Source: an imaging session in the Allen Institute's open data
# A neuron in visual cortex whose few visual inputs pull in opposite directions

About half of the neurons near the surface of mouse primary visual cortex fail to respond to drifting gratings, the standard test of vision. Such a cell might receive no visual input, or it might receive strong excitation that inhibition holds in check. This session looked at the excitatory synapses of one neuron whose faint calcium signal showed no clear grating response. The picture fits neither account well.

The neuron does receive visual messages, some of them sharply tuned and precisely timed. But a grating leaves most inputs almost untouched, turns a few up and about as many down, and does not measurably change the total glutamate on the sampled dendrites. What does move the total is a succession of brief surges, shared across the dendrites and unrelated to the screen. The cell's rare calcium events come during rises in this shared input.

## The cell and the experiment

The neuron has spiny dendrites and a cell body about 120 µm below the surface, which makes it very probably a pyramidal cell of upper layer 2/3. Cells of this kind collect thousands of excitatory synapses from their neighbours, from layer 4 and from more distant regions. In other work, in anaesthetised mice, about 50% of neurons in upper layer 2/3 responded to gratings, and the share nearly doubled by layer 4. Yet 95% of layer 2/3 cells responded to applied glutamate, so the unresponsive ones were not simply unhealthy (O'Herron and colleagues, eNeuro, 2020).

This cell, in a 15-week-old wild-type male mouse, carried two sensors. The green one, iGluSnFR4f, flashes where glutamate reaches the membrane and can resolve release at single synapses (Aggarwal and colleagues, Nature Methods, 2025). The red one, jRGECO1a, reports calcium in the cell body, an indirect sign of firing. A fast two-photon microscope followed two planes at once, 90 and 121 µm deep. They held 274 usable release sites, up to about 160 µm along the dendrites from the cell body. A site is roughly a synapse, although very close neighbours can share a signal.

For 24 minutes the mouse viewed full-field gratings drifting at two cycles per second in eight directions. Each lasted two seconds and was followed by a one-second gap. Every direction, and a blank, appeared 50 times. There was no task, and no record of running or pupil size is available.

Signal sizes below are changes in fluorescence relative to baseline. An "event" is a flash that stands well clear of the noise. The median site produced one about every seven seconds, and smaller releases went uncounted.

## 1. Gratings turn a few synapses up and a few down, while the total stays level

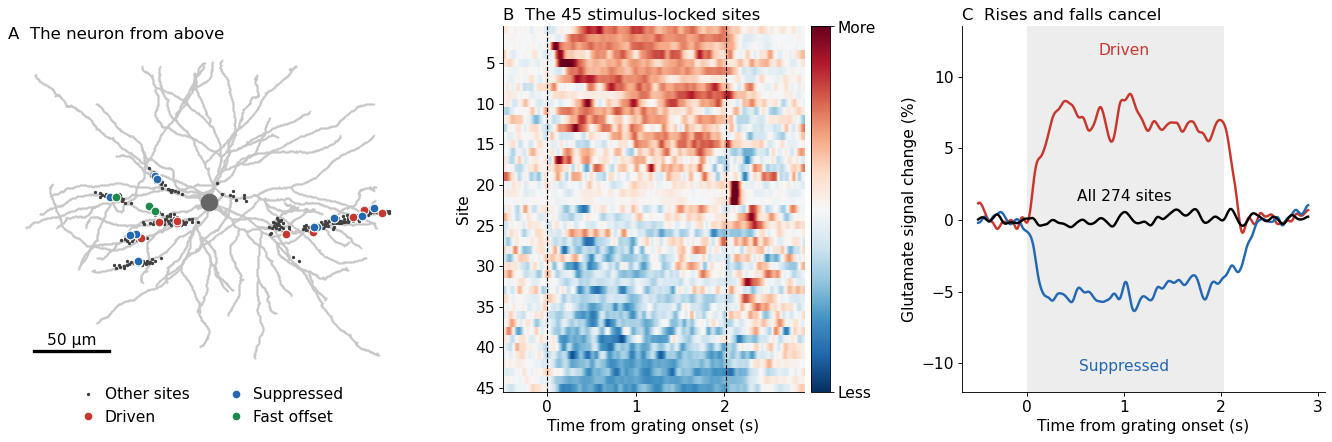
*A, the traced dendrites and recorded sites. B, average time courses of the stimulus-locked sites, each on its own scale; dashed lines mark the start and end of the grating. C, driven and suppressed groups of about 15 sites each, measured on trials not used to choose them, and the mean of all sites.*

Across all sites, gratings changed the glutamate signal by −0.04%, with a 95% confidence interval of −0.6% to +0.5%. Sites produced 0.194 events per second during gratings and 0.198 during blanks, which leaves room for an increase of about 4% at most. The total had no preferred direction and no burst at grating onset.

Beneath that flat line, 45 sites (16%) had a time course locked to the stimulus. They amount to 38 if neighbours within 2 µm are counted once. Ten sites rose significantly over the grating as a whole and twelve fell. Others responded only briefly, or after the grating ended. On independent trials, a slightly broader driven group rose by 6.9% and the matching suppressed group fell by 5.1%. Compared with blanks, event rates went from 0.22 to 0.32 per second in the first group and from 0.26 to 0.20 in the second. The two changes came almost together, reaching half size at about 75 and 95 ms.

The two groups offset each other, but the total is flat mainly because most sites hardly responded. Either group unopposed would shift the overall mean by only about 0.3%, less than its uncertainty. The stimulus accounted for more than 1% of the moment-to-moment variance, imaging noise included, at just 12 sites. Weak responses were surely missed, and the true responsive share may be nearer a third. But the unresponsive sites were not silent: they produced events as often as the responsive ones. Nor did the two signs form local clusters. Sites 3 to 10 µm apart on a dendrite were no more alike than chance.

A fall in glutamate means that the sending axon has become less active or releases less. Ordinary inhibition of the receiving cell would not produce it. The likely mechanism is therefore upstream, where a large grating excites some cortical neurons and, through inhibitory interneurons, quiets others. This cell appears to draw on both populations about equally.

## 2. A few inputs are sharply tuned, and they hold their preferences

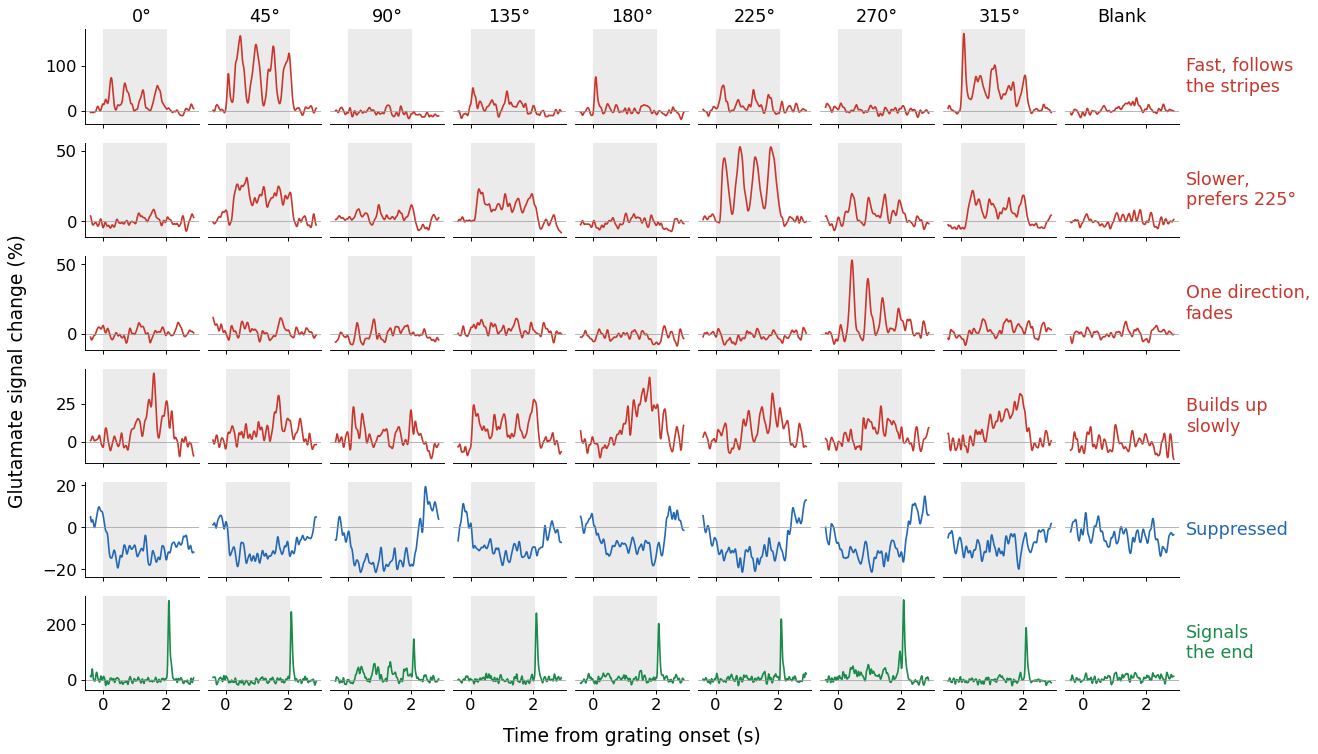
*Average responses of six clear examples to each direction and to the blank. Shading marks the grating. Each row has its own scale.*

Fifteen sites (5%) clearly distinguished among directions, and about as many again did so weakly. They did not agree on a favourite. Strong examples preferred 45°, 135°, 225° and 270°. The ten most informative sites together identified the direction of a single unseen trial 53% of the time, where chance is 12.5%. The sum of all sites managed 15%. Information about direction thus reaches the dendrites, but simple addition discards it.

The inputs also differed in timing. About nine sites pulsed in step with the passing stripes, as expected if their axons come from simple cells or thalamic neurons, which care where a bright or dark bar falls. The fastest driven site reached half its peak 55 ms after onset. Most other clear examples took between 90 and 400 ms, and one needed about 0.9 s. One site answered almost only to 270° and faded from 53% on the first stripe to 18% on the fourth. Another was as strong on the fourth stripe as on the first. These inputs are spread out in time as well as in preference, so they do not arrive as one volley. The variety probably reflects different sending cells, and perhaps differences in how quickly their terminals tire.

Preferences were stable. At about a dozen sites found to be tuned in the first half of the session, tuning curves in the second half matched with a median correlation of 0.81. Preferred orientation moved by a median of about 8°. Working backwards from the second half gave 0.68 and 12°, and interleaved trials, which leave no time for drift, gave 0.85 and 8° to 11°. The flat total is therefore not the average of inputs that keep changing their preferences.

## 3. The sharpest visual signal marks the end of the grating

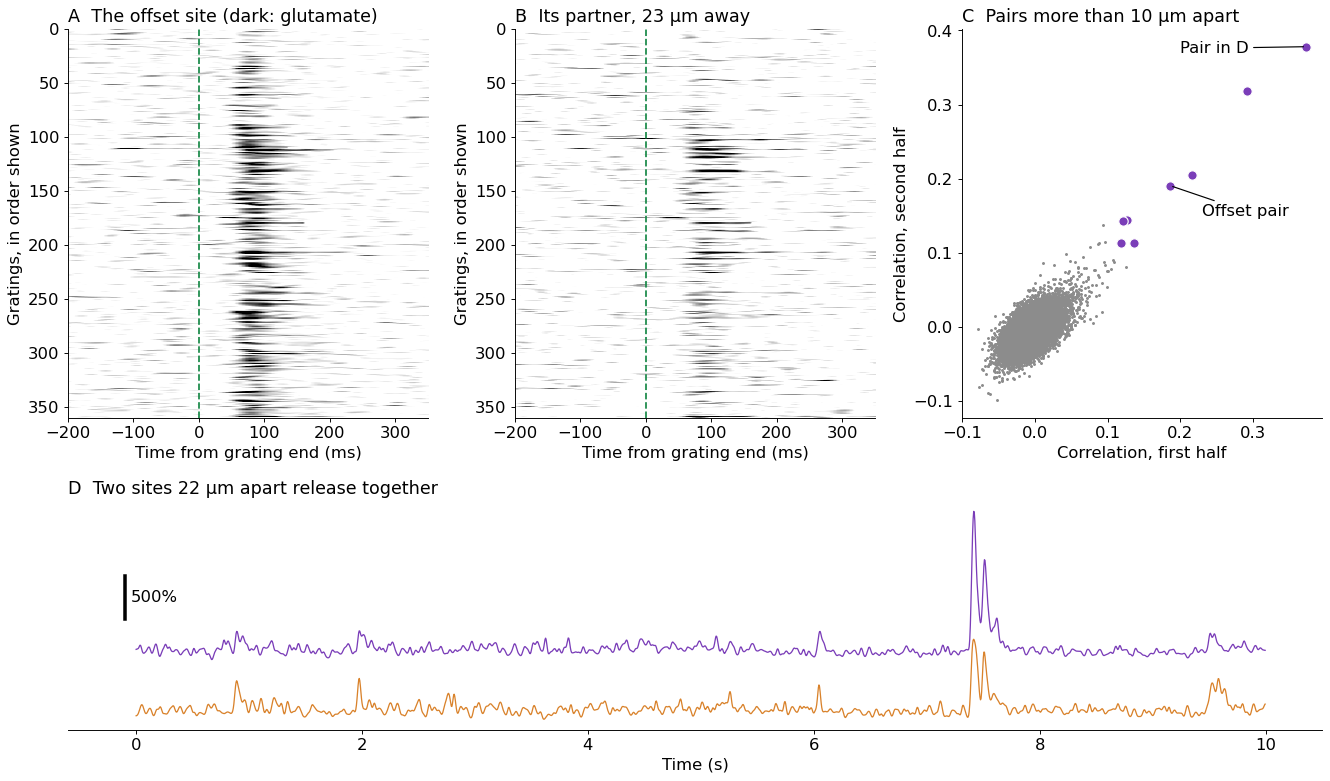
*A and B, two sites around the end of each grating, one row per trial. C, correlations between distant sites, beyond what the stimulus and the overall level of input explain; purple pairs exceed 0.1 in both halves of the session. D, ten seconds from the most strongly coupled pair.*

The site most tightly locked to the stimulus was nearly indifferent to a grating's arrival. When the grating vanished, it produced a pulse averaging 280%. The pulse reached half height at 58 ms, peaked at 75 ms and was only about 45 ms wide. A clear event followed 47% of 360 grating endings, against only a few per cent of grating onsets or blank endings. Every direction worked, with the rise time staying between 56 and 62 ms, although the size varied about twofold.

A second site 23 µm away gave a smaller pulse at the same moment. For a given direction, the sizes of the two pulses rose and fell together from trial to trial, with a correlation of 0.54, against 0.01 for a typical site. The two were also coupled at other times. A third, weaker site lay within 5 µm of the first. Stray light from the screen could not single out three sites or arrive 58 ms late. One axon serving all three is the simplest explanation. The first and third sit on a thin, untraced process, however, which could be a passing labelled axon. Only the second lies on a dendritic shaft of this cell.

The pulse grew early in the session. It followed 23% of endings in the first five minutes and 47% to 53% in each later period. The partner's response grew too, whereas the first site's event rate at other times changed little. A change in alertness, in focus or in the sending cell could each contribute, so this is not evidence of learning.

The pulse is as prompt as the fastest onset response, which suggests a short route from the retina. It is not simply a rebound from suppression, because it also followed 90° and 270° gratings, which raised the site's signal by 12% and 15%. A reasonable guess is a cell that fires when its patch of screen suddenly changes brightness. The whole screen may also have dimmed at that moment, judging by the stray light described below. Slower responses followed at other sites, reaching half height about 155 and 180 ms after the grating ended.

## 4. The previous grating leaves only a faint trace

A blank gave the inputs four seconds of rest instead of one. This did not detectably alter the next response: the driven group's signal was higher by 1.6 percentage points, with an interval of −0.9 to 4.1. Nor did the offset pulse depend on whether the preceding trial had been a blank.

The suppressed inputs showed some sign of overshoot. Late in the gap after a grating, they produced about 0.10 more events per second than after a blank (p = 0.002), although their mean fluorescence was not clearly raised. This would fit a rebound in sending cells that have just been inhibited. Rebound is not the whole reason they look suppressed, because gratings also pushed them 4.5% below their level late in a blank, when it had largely passed.

## 5. Some distant sites behave like terminals of one axon

Two sites more than 10 µm apart were normally almost independent, with a median correlation of 0.02. Among 35,365 such pairs, eight stayed above 0.1 in both halves of the session, even allowing for the stimulus and for fluctuations common to all sites. No pair was comparably anticorrelated. The offset pair was one of the eight.

The three strongest pairs had correlations of 0.21 to 0.38 and no detectable grating response. When the less active member produced an event, its partner did so within 20 ms on 45% to 51% of occasions. Chance was 1% to 2%. Their signals lined up with no lag at a resolution of 5 ms, and their immediate neighbours did not share the coupling. That argues against tissue movement, spreading glutamate or one source blurred across both planes. One of these pairs lay 90 µm apart, on opposite sides of the cell body.

The probable mechanism is a branching axon that delivers each spike to two places, with failed release and missed detection breaking some of the coincidences. Anatomy makes this plausible. In an electron-microscope reconstruction of mouse visual cortex, about 11% of connections between layer 2/3 pyramidal cells had more than one synapse, and double contacts lay a median of 46.5 µm apart (Dorkenwald and colleagues, eLife, 2022). The eight pairs here were 20 to 133 µm apart, with a median of 38 µm. Two tightly synchronised sending cells would look similar, especially for the weaker pairs. Three pairs, including the strongest, contain a site that could not be assigned to the traced tree.

## 6. The total input moves in surges that ignore the screen

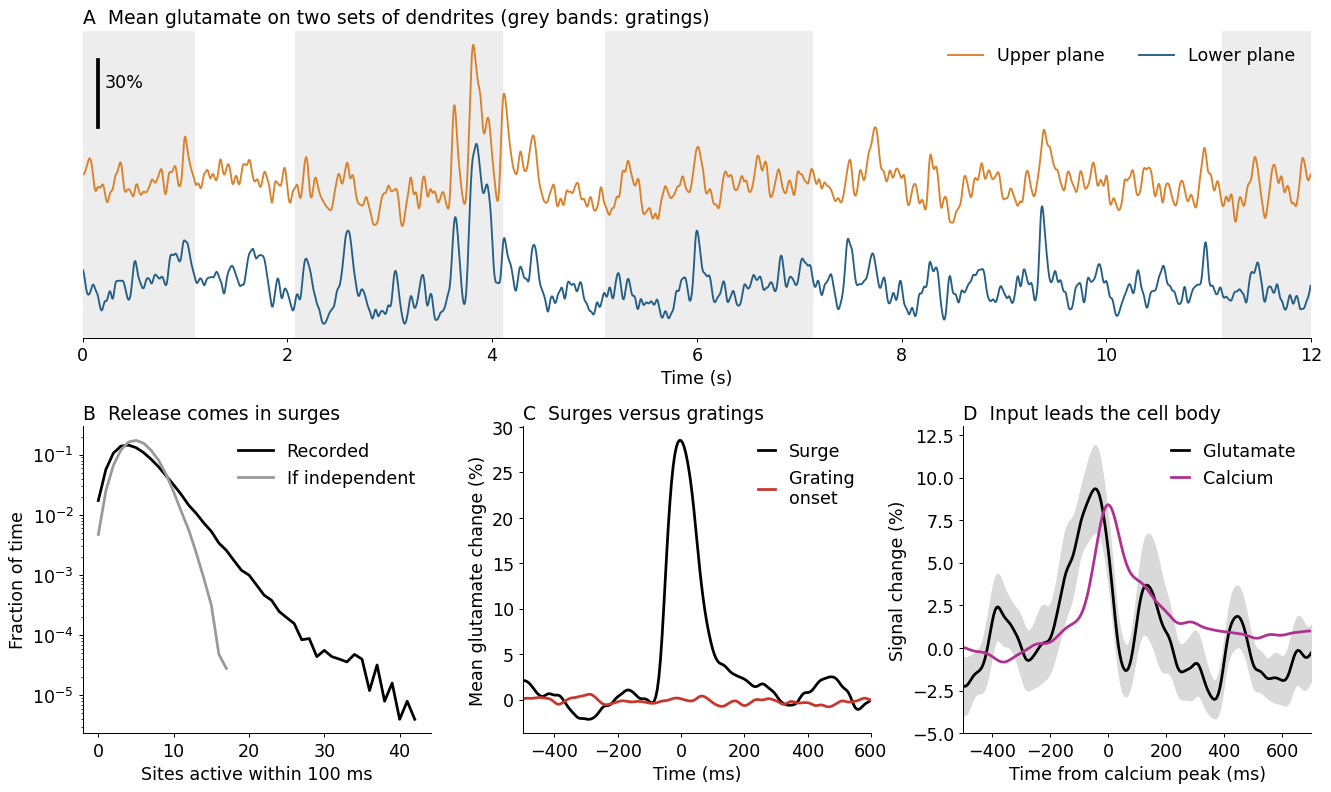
*A, a stretch containing a large surge. B, how many sites are active at once, compared with the same sites shifted independently in time. C, the average surge and the average grating onset. D, mean glutamate, with its standard error, around calcium events in the cell body.*

Weak correlations add up when hundreds of synapses share them. The mean input to dendrites in the upper plane tracked that in the lower plane with a correlation of 0.61. The value was the same during gratings (0.61) and blanks (0.62). It fell to zero between different showings of the same grating, so the stimulus contributed essentially nothing to it.

In a typical 100 ms, about five sites produced an event. On 90 occasions in 21 minutes, 20 or more did so, and once 42 did. The same sites, made independent, almost never reached 20. These surges are the upper end of a continuous range. They lasted about 100 ms, raised the mean signal by 29% and always involved both planes. Gratings filled 59% of the time and contained 54% of the surges, which is no different from chance.

Brain movement is an unlikely cause. Surges were no more common near moments when the image was disturbed. A shift in focus should also brighten some sites and dim others, whereas 99% of sites varied in the same direction as the opposite plane. Some of the signal may be glutamate spreading from synapses on neighbouring cells, but that too would reflect collective activity.

The surges most likely mark brief episodes in which much of the surrounding network fires together. Whether these arise locally or accompany whisking, eye movements or shifts in arousal cannot be told from this session.

## 7. Calcium events in the cell body accompany rises in shared input

The cell's firing could be seen only dimly. About four fifths of the red signal was leakage from the green sensor, and it faded by 70% over the session. With the leakage removed, the cell body showed 24 clear calcium events in 21 minutes, most in the first 15, against only one downward deflection of similar size. They were probably bursts, with single spikes missed.

Twelve fell during gratings, where chance predicts 14. The red signal did step up by 0.4% during gratings, with no significant direction preference. But that step was complete within 50 ms, before even the fastest input had reached half its peak, and it grew as the cell's fluorescence faded. It is most likely light from the screen.

The calcium events were related to the dendrites instead. Of 22 with enough surrounding recording, 19 had above-average glutamate over the 150 ms before their peak (p < 0.001 for the mean rise, against random times). The mean input peaked at about 9%, some 45 ms before the calcium peak and just as calcium was climbing. The rise appeared in both planes, including the one that did not contain the cell body. This fits coincident input pushing the neuron to fire, although the calcium sensor's own lag could produce a lead this short.

A large surge was neither necessary nor sufficient for a calcium event, however. Only three of the 24 followed one of the 90 surges. Inhibition may rise along with excitation and veto most of them, and the deciding synapses may lie on dendrites that were not imaged.

## What this neuron suggests

For this one cell, the absence of a clear grating response can already be seen in its excitatory input. Few of the sampled synapses are strongly visual, those few disagree about direction and timing, and the increases are matched by decreases. No hidden barrage of excitation is needed to explain it.

That conclusion has limits. A modest spiking response could have escaped the calcium sensor. The sites are a small sample of the cell's synapses and leave out its most superficial branches. Glutamate signals do not reveal how strongly each synapse acts on the cell, and inhibition was invisible. The cell's receptive field was not mapped, so the screen may have covered it poorly. Only one stripe width and speed were shown, and large patterns are known to suppress many upper-layer neurons. A small patch or a natural scene might bring these same inputs into agreement. Whether unresponsive neurons in general are supplied in this way remains a guess.

